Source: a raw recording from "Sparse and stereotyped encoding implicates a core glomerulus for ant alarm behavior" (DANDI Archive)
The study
The authors image odour-evoked calcium in the antennal lobe, the brain's first smell centre, of living clonal raider ants (Ooceraea biroi). They ask how alarm pheromones are represented across glomeruli and how alike this is between individuals.

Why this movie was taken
It is one of many recordings, in several ants, of alarm pheromones, general odorants or a paraffin oil control. Here a worker aged 97-104 days received the alarm pheromone 4-methyl-3-heptanol (3%) from 2.3 to 7.3 s. GCaMP6s is expressed in olfactory sensory neurons (ObirOrco-QF2, 15xQUAS-GCaMP6s; the line also carries ie1-DsRed); their axons end in glomeruli, which brighten as calcium rises. Right antennal lobe, two-photon; up is lateral, right is anterior, though the picture may be rotated or mirrored. Left: fluorescence, dim planes brightened, fixed contrast. Right: largest dF/F among planes against the first two volumes, black 0% or less to white +223%; falls are not shown, and movement or depth drift can cause speckle, patches or bright edges. Both are projections of 8 of 33 planes (35-140 µm deep), so depth is lost. Sideways shifts were corrected. 40 frames, about 1.2 s apart, 0-47.18 s; 0.385 µm per pixel.

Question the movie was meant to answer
Does fluorescence in the antennal lobe change around the odour, and if so where, when and for how long?

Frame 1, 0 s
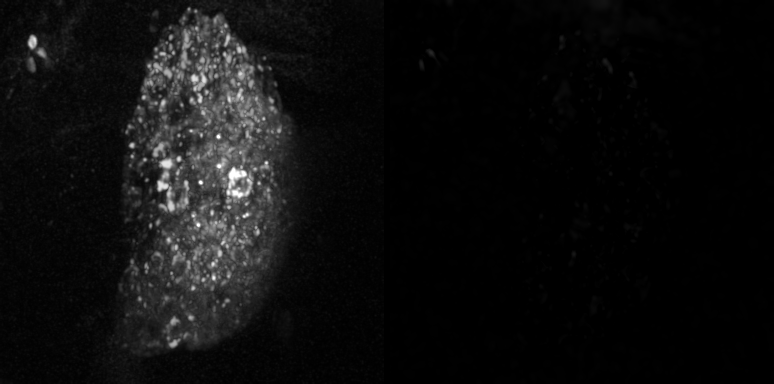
The olfactory sensory neurons of this ant are at rest, because the pheromone arrives only at 2.3 s. Their cell bodies sit in the antenna and send axons into the antennal lobe, the elongated labelled body here. In ants generally, neurons expressing the same odorant receptor converge on one glomerulus, and clonal raider ants have about 500 of them. An odorant that opens a receptor-Orco channel depolarises the neuron, and calcium enters its terminals and drives transmitter release onto projection neurons and local interneurons. GCaMP6s is driven through Orco, so it reports this sensory input and not the output of those unlabelled partners.

Axons and terminals fill the lobe with resting fluorescence. The many bright puncta and two brighter clusters probably reflect dense terminals, high indicator expression or aggregates; brightness alone does not show activity. Individual glomeruli are hard to separate because depths overlap.

The dF/F map is almost black, with faint specks, but this volume helps define the baseline, so it would be near zero even with steady spontaneous firing. 4-methyl-3-heptanol, an alarm pheromone, will now test whether calcium rises in a few glomeruli or across many. A sensory response should start after odour onset and fill a compact, glomerulus-sized area.

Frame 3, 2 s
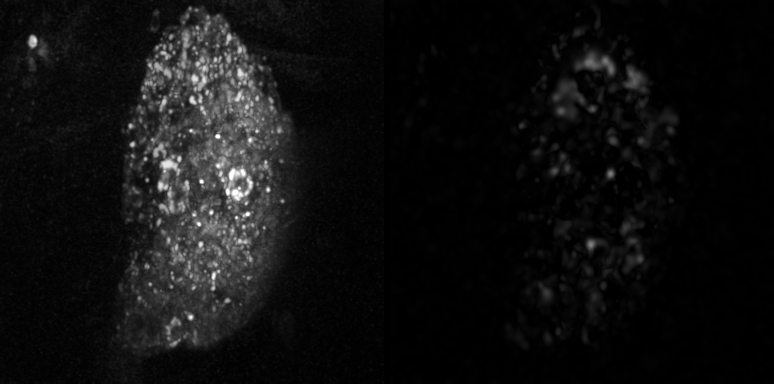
The antennal lobe has probably shifted in depth just as the pheromone arrives, so a sensory response cannot yet be read with confidence. This volume falls right at odour onset, about 2.4 s, leaving little time for odorant to reach the antenna, open receptor-Orco channels and raise terminal calcium enough for GCaMP6s to brighten.

The dF/F map has gone from nearly black to faint patches and specks across the whole lobe, without one compact glomerulus standing out. Meanwhile the two bright clusters have changed shape, many puncta have been replaced by others, and one of the labelled bodies outside the lobe has faded, as expected if tissue moved through the imaging planes. The ant's muscles or haemolymph pumping could move the brain this way, perhaps startled by the stimulus.

The broader patches near the narrow, probably lateral, end could include early terminal calcium. A real response should persist or grow there in the following volumes.

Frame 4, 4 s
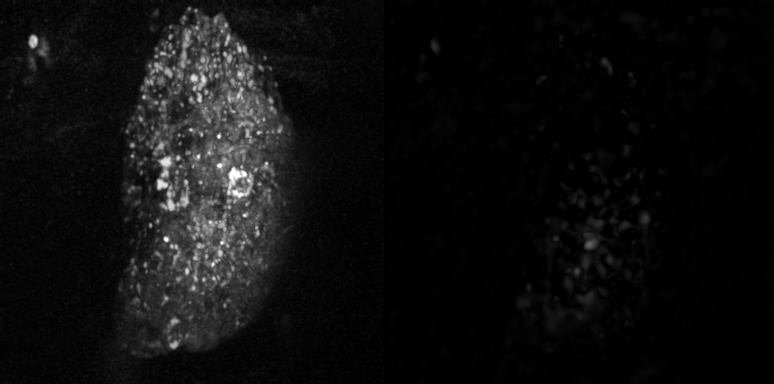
The sensory terminals still show no clear response to 4-methyl-3-heptanol, although the odour has been on for more than a second. Receptor-Orco currents and GCaMP6s could plausibly report strong calcium entry by now, but a weak or slowly building response cannot be excluded.

The patches near the probably lateral end, which I suggested might include early calcium, have almost vanished. Terminals driven by continuing odour would more likely hold or gain calcium, so that brightening was probably tissue movement. Faint speckle now fills the opposite, probably medial, half, and the labelled body outside the lobe has brightened again with the bright clusters changing shape. This suggests that the brain is partly returning, or tilting, through the imaging planes.

One small spot in the medial half has stayed in place through both volumes. It could be an active terminal patch, but it looks smaller than a whole glomerulus and sits among speckle, so a displaced punctum is equally possible.

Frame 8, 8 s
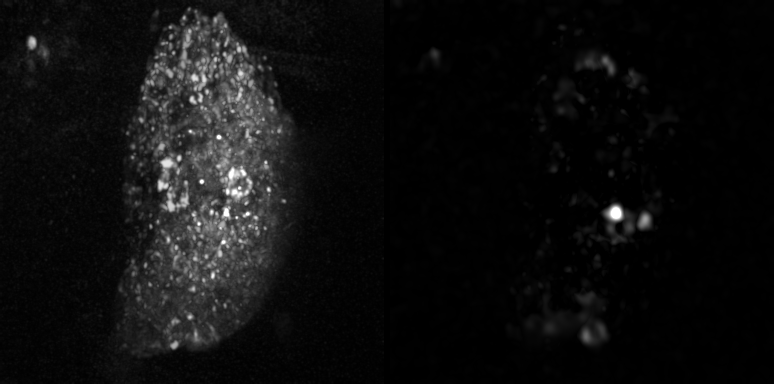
The sensory terminals of a few glomeruli now appear to respond to 4-methyl-3-heptanol. One compact spot, about 5 µm wide, beside the probably anterior of the two bright clusters switches on at about 6 s, reaches the top of the dF/F scale by 7 s and is still clipped there now, about a second after odour offset, so its peak cannot be read. Lingering odorant and slow GCaMP6s decay could explain that persistence.

The brain still seems to swing between depths, with patches at the lateral end alternating with speckle in the medial half. At 7 s the tissue section closely resembles the one at 4 s, when the spot was absent, yet fluorescence there has nearly doubled; calcium entry explains that better than movement. A smaller neighbour appeared earlier, at about 5 s, but has waxed and waned with the swings; it is probably active, with movement altering its apparent strength.

At 8 s a ring appears against the spot, and another at the medial end; both are new and need to persist. Most of the lobe stays quiet, so the input looks sparse. The medial spot I kept open at 4 s has not held, so it was probably a displaced punctum.

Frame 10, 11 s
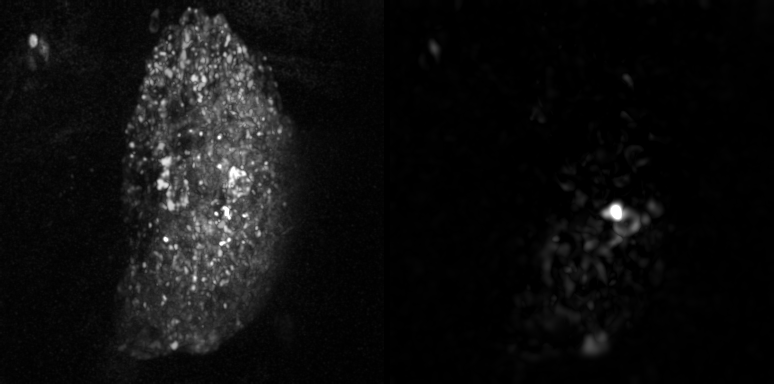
The sensory terminals at the main spot remain strongly loaded with calcium more than three seconds after 4-methyl-3-heptanol ended. The spot still fills with saturated dF/F, so a modest decline or a further rise could be hidden. GCaMP6s decay accounts for part of this; lingering odorant or continued receptor-neuron firing probably adds to it.

The ring beside it has held its place through all three volumes and is now more complete. The main spot lies on its edge, so the two may belong to one glomerulus about 10 µm across. In hornets, sensory axons form claw-like endings in the outer rim of each glomerulus (PMC5469875), which would leave a dim core like this one, but movement may also shape it. The medial-end signal has persisted too, although it has lost its ring form and is probably a weaker responder.

The smaller neighbour stays bright to about 10 s, then drops sharply. Because widespread speckle returns to the medial half in the same volume, that drop may reflect another depth shift rather than calcium clearance. The input still looks sparse.

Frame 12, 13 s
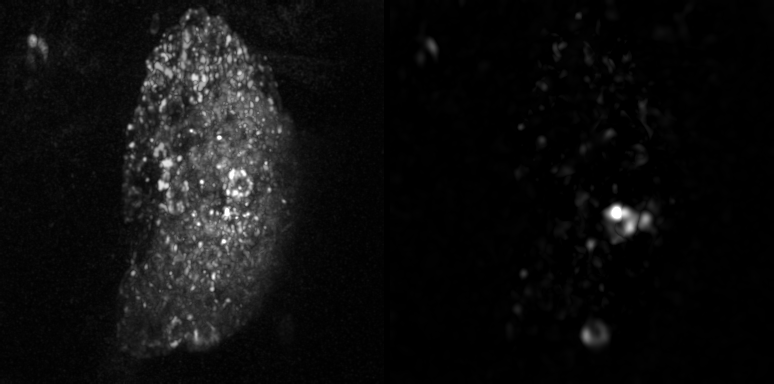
The sensory terminals of the ring-shaped glomerulus are still gaining calcium nearly six seconds after 4-methyl-3-heptanol ended. Its strong side has about doubled since 10 s, from roughly +60 to +120% dF/F, although the tissue section is almost the same in those two volumes. A return in depth therefore does not explain the rise; late-arriving odorant or continued receptor firing probably does. The main spot on its edge remains saturated, so its course cannot be judged.

The smaller neighbour, which had dropped sharply at 11 s, recovers over the next two volumes without new odour. That supports my suspicion that tissue moved out of the best depth: calcium had not simply cleared. Speckle also fades from the medial half and reappears laterally, as in the earlier swings.

At the medial end, the signal regains its ring shape, and a similar outline now appears in the fluorescence itself. This favours a real glomerulus with terminals concentrated in its rim, responding more weakly than the main one. The input therefore remains restricted to a few sites, with most of the lobe quiet.

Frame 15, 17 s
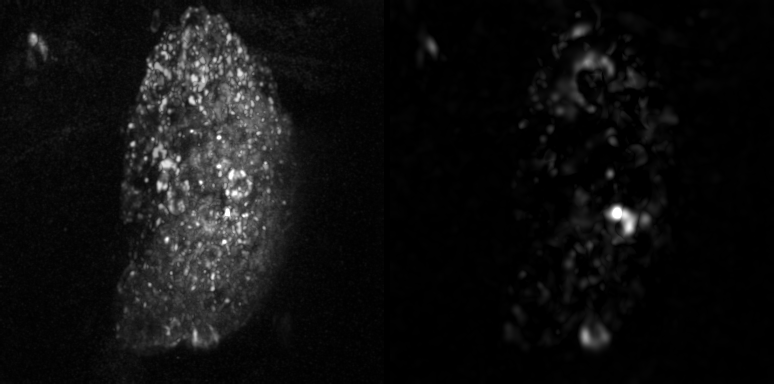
The sensory terminals of the ring-shaped glomerulus reach their strongest signal, about +160% dF/F on the strong side, and hold it from 14 to 17 s, seven to ten seconds after 4-methyl-3-heptanol ended. The section now resembles the one at 2 s, when that side showed only about +30% and the main spot and medial-end glomerulus almost nothing. Movement alone therefore cannot make these signals; calcium has accumulated at all three sites. The main spot stays near saturation, the ring's weaker side fades, and by 17 s the smaller neighbour has dimmed. Those weaker parts may be clearing calcium first.

An arc and diffuse patch at the lateral end strengthen at about 15 s and persist around a dark core. The same arc, equally strong, was present at 2 s, just as the odour began, and again faintly at 5 and 8 s, so displaced tissue explains it better than delayed receptor-neuron firing. Speckle then spreads through the medial half without the lateral patches disappearing, so my two-depth swing was too simple; the brain may be tilting or slowly drifting. The medial-end glomerulus also reaches its brightest, with one limb of its rim strongest.

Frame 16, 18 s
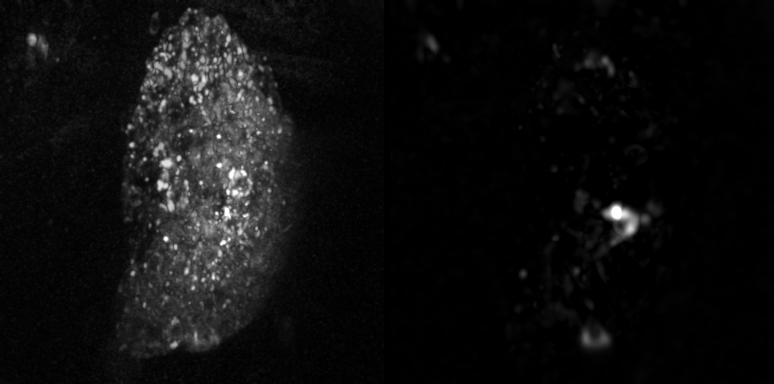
The sensory terminals at the main spot stay heavily loaded with calcium about eleven seconds after 4-methyl-3-heptanol ended, with dF/F still near saturation. The ring beside it partly closes again around its dark core, without new odour. I suggested at 17 s that its weaker side might be clearing calcium first; this recovery makes a changed section through the glomerulus more likely.

The lateral arc and diffuse patch mostly collapse within this single volume, leaving a short curved remnant, while the scattered speckle across the lobe thins at the same time. Such a joint loss fits tissue returning toward its baseline depth better than independent calcium clearance, so most of that lateral signal was probably movement. The medial-end glomerulus persists and regains an open, dark-centred outline.

The sites that hold through this shift, the main spot with its adjoining ring and the medial-end glomerulus, are therefore the best-supported responders, and the sensory input still looks sparse and long-lasting.

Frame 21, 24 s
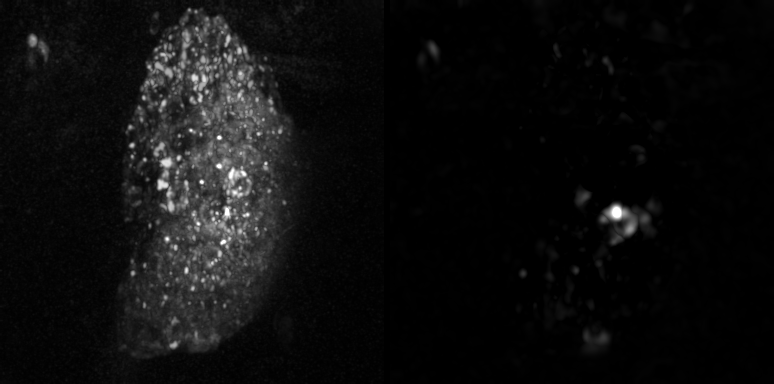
The sensory terminals of the responding glomeruli are now clearing calcium, although the main spot remains near saturation almost 17 seconds after 4-methyl-3-heptanol ended. The tissue section at 24 s is nearly the same as at 18 s, so the two can be compared: the ring's strong side has fallen from about +130 to +80% dF/F, and the medial-end glomerulus has roughly halved. The medial-end signal has been lower since 18 s and drops further after 22 s. Movement cannot easily explain losses in matched sections, so receptor firing has probably declined, letting pumps and exchangers remove calcium faster than it enters.

Lateral patches flare at 22 s and largely vanish by the next volume. GCaMP6s would not normally decay so completely that fast, which strengthens the view that these patches are movement.

A dim patch on the other side of the main spot from the smaller neighbour is no stronger than it was at 16 to 18 s. It stays far weaker than the ring and needs no late response to explain it.

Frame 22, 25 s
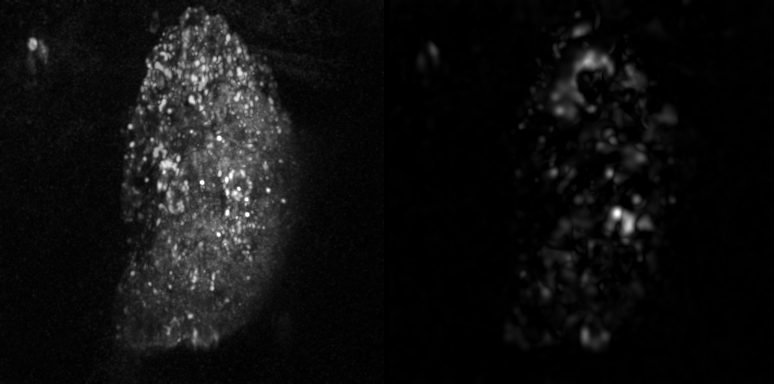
The brain has probably moved in depth again, more than 17 seconds after 4-methyl-3-heptanol ended, and this changes which terminals are sampled. Within one volume the lateral arc returns around its dark core, speckle spreads through the lobe and the bright clusters change shape. The arc resembles the one at 15 s, and its recurrence without new odour fits the same displaced tissue re-entering the planes better than renewed receptor-neuron firing.

The main spot keeps a near-saturated centre, although its bright area is much smaller, and the medial-end signal remains. The ring loses its outline while its strong side rises from about +80 to +130% dF/F. That rebound does not mean new calcium: this displaced depth favours the strong side, and in the similar section at 16 s it showed about +160%, with the main spot and medial-end glomerulus stronger too. The comparison therefore supports the clearance I read at 24 s. The smaller neighbour holds about its previous strength, with a more wedge-like outline, so a changed section has reshaped it rather than removed it.

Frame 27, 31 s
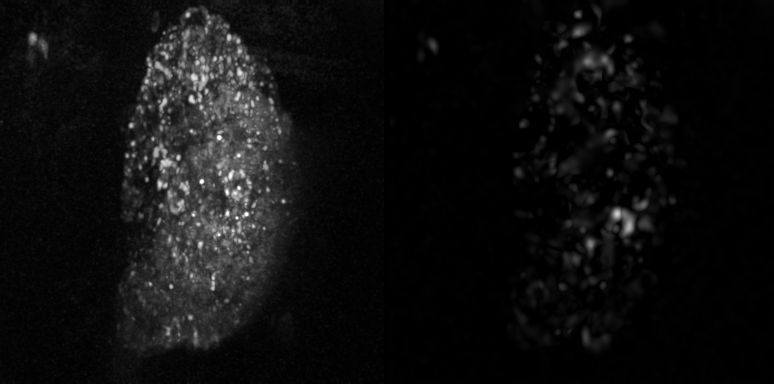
The sensory terminals keep clearing calcium 18 to 24 seconds after 4-methyl-3-heptanol ended. While the brain stays displaced for about five seconds, the ring's strong side declines slowly from about +130 to +105% dF/F and the medial-end glomerulus falls by about a third, although the lateral arc at 30 s is at least as strong as at 25 s. Fading at the responding sites without fading of the arc points to calcium extrusion outpacing entry, as lingering odorant thins and receptor firing falls. The main spot falls further, clearly below saturation from 27 s, and recovers only slightly at 31 s; part of that faster fall probably comes from a poorer section through it.

The lateral arc and its neighbouring patches hold until 30 s, dip together at 29 s, then mostly collapse together within one volume. Such shared changes across separate sites fit movement rather than independent glomerular responses. The smaller neighbour weakens gradually over the same period and does not vanish in that step. The ring regains a curved rim beside a dark core, and the medial-end glomerulus remains weakly raised. The slow decay stays confined to those few sites.

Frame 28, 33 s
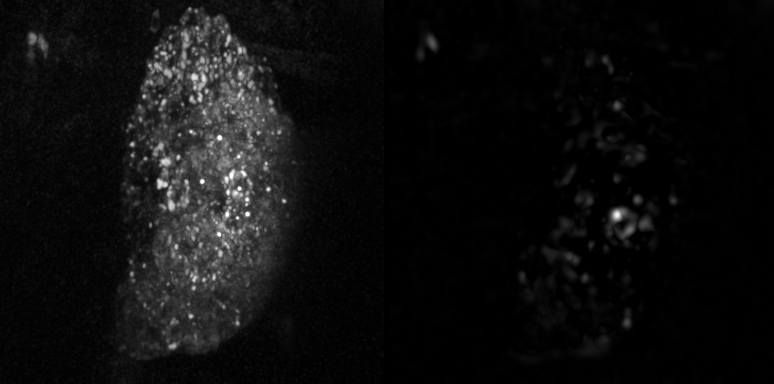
The sensory terminals beside the anterior cluster still hold raised calcium about 25 seconds after 4-methyl-3-heptanol ended, and they now stand out more cleanly. The brain has probably moved closer to its baseline depth, because the remaining lateral arc and much of the speckle fade together in one volume while puncta rearrange in the fluorescence.

This section resembles the one at 19 s, and against it the main spot has fallen to about half and the ring's strong side from about +100 to +45% dF/F. The spot looks slightly brighter than at 31 s, but that small gain comes with the depth change, so the slow clearance I described holds. The ring closes around its dark core, though its far side is dimmer, and the main spot is continuous with its rim. The two are therefore probably one glomerulus with uneven sensory input. The smaller neighbour persists as a wedge beside it.

The medial-end signal falls to a faint trace, consistent with weak calcium clearing there, but a changed section could do the same. Faint outlines in mid-lobe were already present at 25 to 30 s with the displaced tissue, and they are weaker now.

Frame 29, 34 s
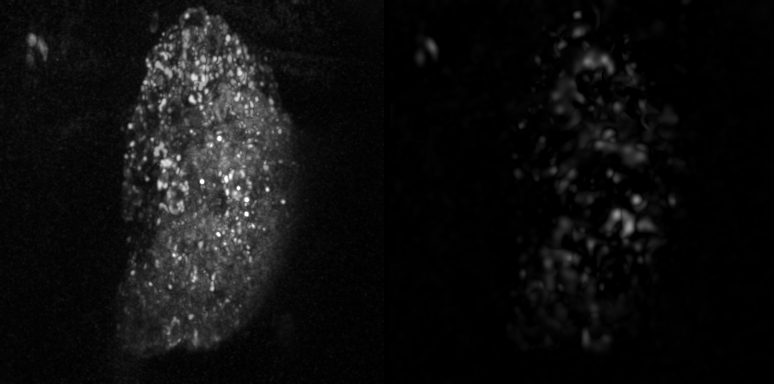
The brain has probably slipped back to its displaced depth about 27 seconds after 4-methyl-3-heptanol ended. The lateral arc reappears around the same dark core while speckle spreads across the lobe and puncta rearrange in the fluorescence, the same combination as at 15 and 25 s. Renewed receptor firing without odour would be unlikely to restore this whole pattern in one volume. The faint mid-lobe outlines brighten into a broken band in the same step, so they are probably displaced tissue too.

Because the section recurs, it still says something about clearance. Compared with 30 s, the ring's strong side has fallen from about +105 to +85% dF/F, and it is now roughly half its strength in the similar section at 15 to 17 s. Calcium in these terminals is therefore still raised but about half cleared. Relative to the last volume, the main spot dims sharply while the rim's far side brightens slightly and the ring opens into a horseshoe; opposite changes within one small site suggest a new section through its rim more than sudden calcium loss. The neighbouring wedge persists, weakly.

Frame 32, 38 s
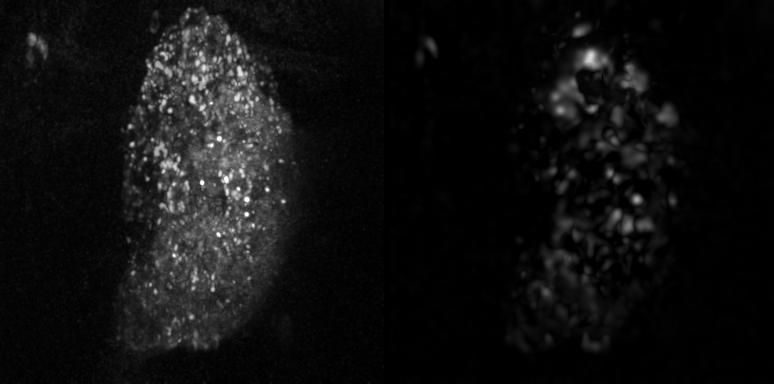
The sensory terminals continue to clear calcium about 30 seconds after 4-methyl-3-heptanol ended, while the brain moves further from its baseline depth. At 35 s the mid-lobe band and medial speckle fade while the horseshoe beside the anterior cluster and the medial-end rim stay clear, which supports residual calcium at those two sites.

The main spot at the tip of the horseshoe brightens strongly at 36 s and is dimmer again by 38 s. It returns only to the strength it had at 31 s, in almost the same tissue section, so this is probably that section passing through the planes rather than a burst of receptor firing.

By 38 s the lateral arc is again the brightest site, as it was at 27 to 30 s, and patches along the whole lateral half rise with it as puncta rearrange. A delayed response in many glomeruli would look similar, but the familiar dark core and shared timing favour displaced tissue. In the matching section at 28 to 30 s the arc was about as strong, yet the ring's strong side has since dropped from about +105 to +70% dF/F and the medial-end rim to about half. The horseshoe's broken look is therefore partly real clearance and partly movement.

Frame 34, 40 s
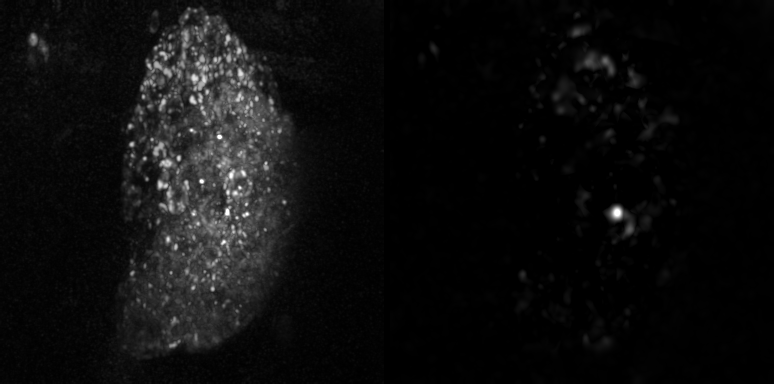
The brain has probably moved back toward its baseline depth about 33 seconds after 4-methyl-3-heptanol ended, uncovering a strong signal beside the anterior cluster. The lateral arc, its neighbouring patches and the medial speckle barely change at 39 s, then mostly collapse together by 40 s as puncta rearrange. A delayed response spread over many glomeruli would not normally clear calcium this abruptly, so I favour displaced tissue for that broad 38 s pattern more firmly.

In the same step, the main spot returns to near saturation, with a short curved rim on one side. The section resembles the one at about 14 s, and against it the ring's strong side has fallen from about +160 to +40% dF/F and the medial-end glomerulus from a clear signal to a faint trace. The sensory input to both glomeruli has therefore largely ended and most of their calcium has cleared. The spot has lost much less. It holds the place it has had since 6 s, so some of its terminals may still be loaded; but it coincides with a bright fluorescent punctum, and a slow shift of that punctum into the planes could also sustain it.

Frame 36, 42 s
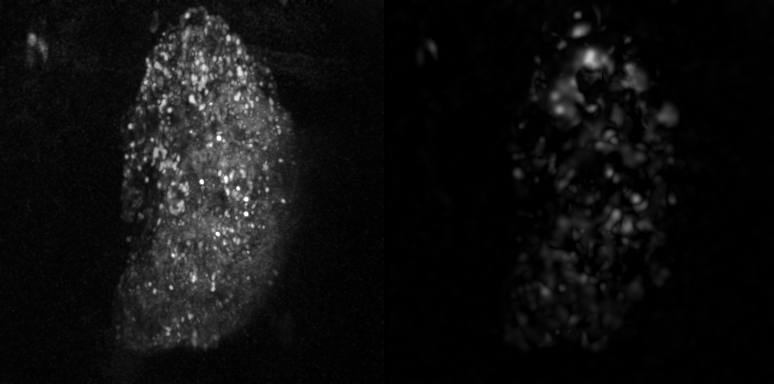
The brain probably lurches back to its displaced depth about 35 seconds after 4-methyl-3-heptanol ended, again changing which terminals are sampled. At 41 s it was near baseline: the lateral patches had faded further and the main spot beside the anterior cluster stayed near saturation with its short curved rim. By 42 s the lateral arc has returned around its dark core, speckle fills the whole lobe and puncta rearrange in the fluorescence.

The spot drops to about a third in that same single volume, and the bright punctum coinciding with it also disappears from that place, so most of the drop is probably tissue leaving the planes. The spot has been similarly weak in this displaced depth since 38 s, and it was already below saturation there at 27 and 28 s, so its dimness is not new. The better guide is the ring's strong side: in the matching section at 28 s it stood at about +110% dF/F and it is now about +55%, although the lateral arc is almost as bright as then. Calcium in those terminals has therefore continued to clear. The medial-end site cannot be distinguished from the speckle.

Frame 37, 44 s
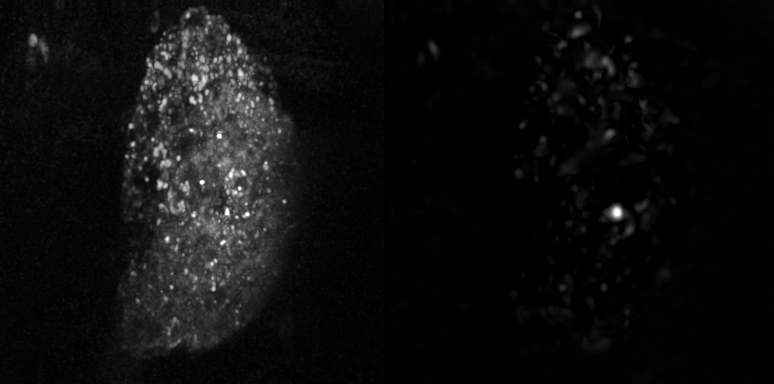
The brain has probably swung back toward its baseline depth about 36 seconds after 4-methyl-3-heptanol ended, bringing the site beside the anterior cluster back into view. Within one volume the lateral arc shrinks to faint remnants and most speckle disappears, while the main spot returns to near saturation in the place and strength it held at 40 and 41 s. No odour was given, so renewed receptor firing is an unlikely cause; its dimness at 42 s was displacement.

A bright fluorescent punctum returns with the spot, so a punctum shifted from its baseline position could still produce it. Terminals still loaded with calcium are the alternative, since no volume before 6 s showed a signal there. The surrounding rim is now only dim fragments: the ring's strong side is about +20% dF/F, down from about +40% at 40 s and a small fraction of its 14 to 17 s peak. The medial-end site is a faint trace. Calcium has probably mostly cleared from both glomeruli, apart from whatever the spot still holds.

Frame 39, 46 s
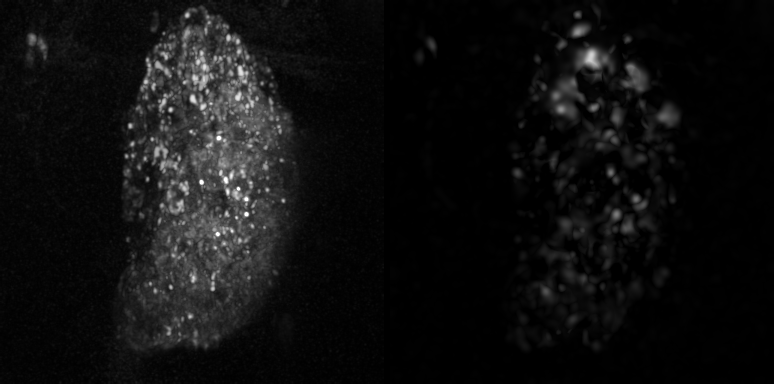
The brain probably moves back to its displaced depth about 39 seconds after 4-methyl-3-heptanol ended, this time in two steps. At 45 s the lateral arc re-forms around its dark core while the medial half stays quiet and the main spot beside the anterior cluster is still bright, though about a third weaker. By 46 s the arc brightens, speckle fills the lobe and puncta rearrange. The lateral end changing first suggests that the brain tilts as well as shifts; spreading receptor-neuron activity is less likely, because the same pattern has recurred without odour.

The 45 s section has a lateral arc as strong as at 2 s and at 14 to 17 s, which allows a comparison: the ring's strong side is near +40% dF/F, against about +30% before the response and +160% at its height. Its terminals have nearly returned to rest, and the curved rim is at most a small residue. The spot then drops to a modest remnant at 46 s as its coincident fluorescent punctum disappears, in step with movement, so a punctum or dense terminals leaving the planes explains that fall better than sudden calcium extrusion.

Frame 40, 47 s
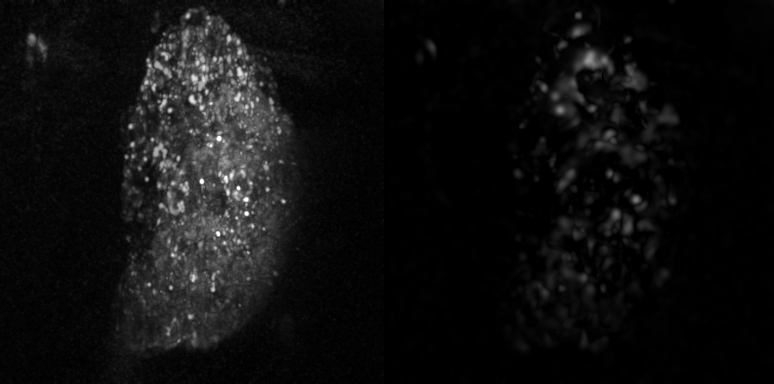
The brain probably stays displaced about 40 seconds after 4-methyl-3-heptanol ended, so the last volume must be compared with earlier displaced ones. The lateral arc keeps its dark core but dims as it extends farther around it. The patches on the probably anterior side of the lateral half fade in the same step, while a short streak brightens in mid-lobe and puncta rearrange in the fluorescence. Such mixed changes fit a slightly different depth or tilt better than calcium clearing everywhere. The main spot remains a modest remnant with a short curved rim, the ring's strong side is about +40% dF/F, a third of its level in the displaced volume at 25 s, and the medial-end site is lost in speckle.

Across the movie, the best-supported sensory response is sparse: a ring-shaped glomerulus beside the anterior cluster, with a bright spot on its rim, and a weaker one at the medial end, load with calcium from about 6 to 8 s. In matched sections the ring builds until 14 to 17 s, falls to about half by 34 to 36 s and is close to its pre-response level by 45 s. Only the spot's end cannot be timed, because it comes and goes with movement.

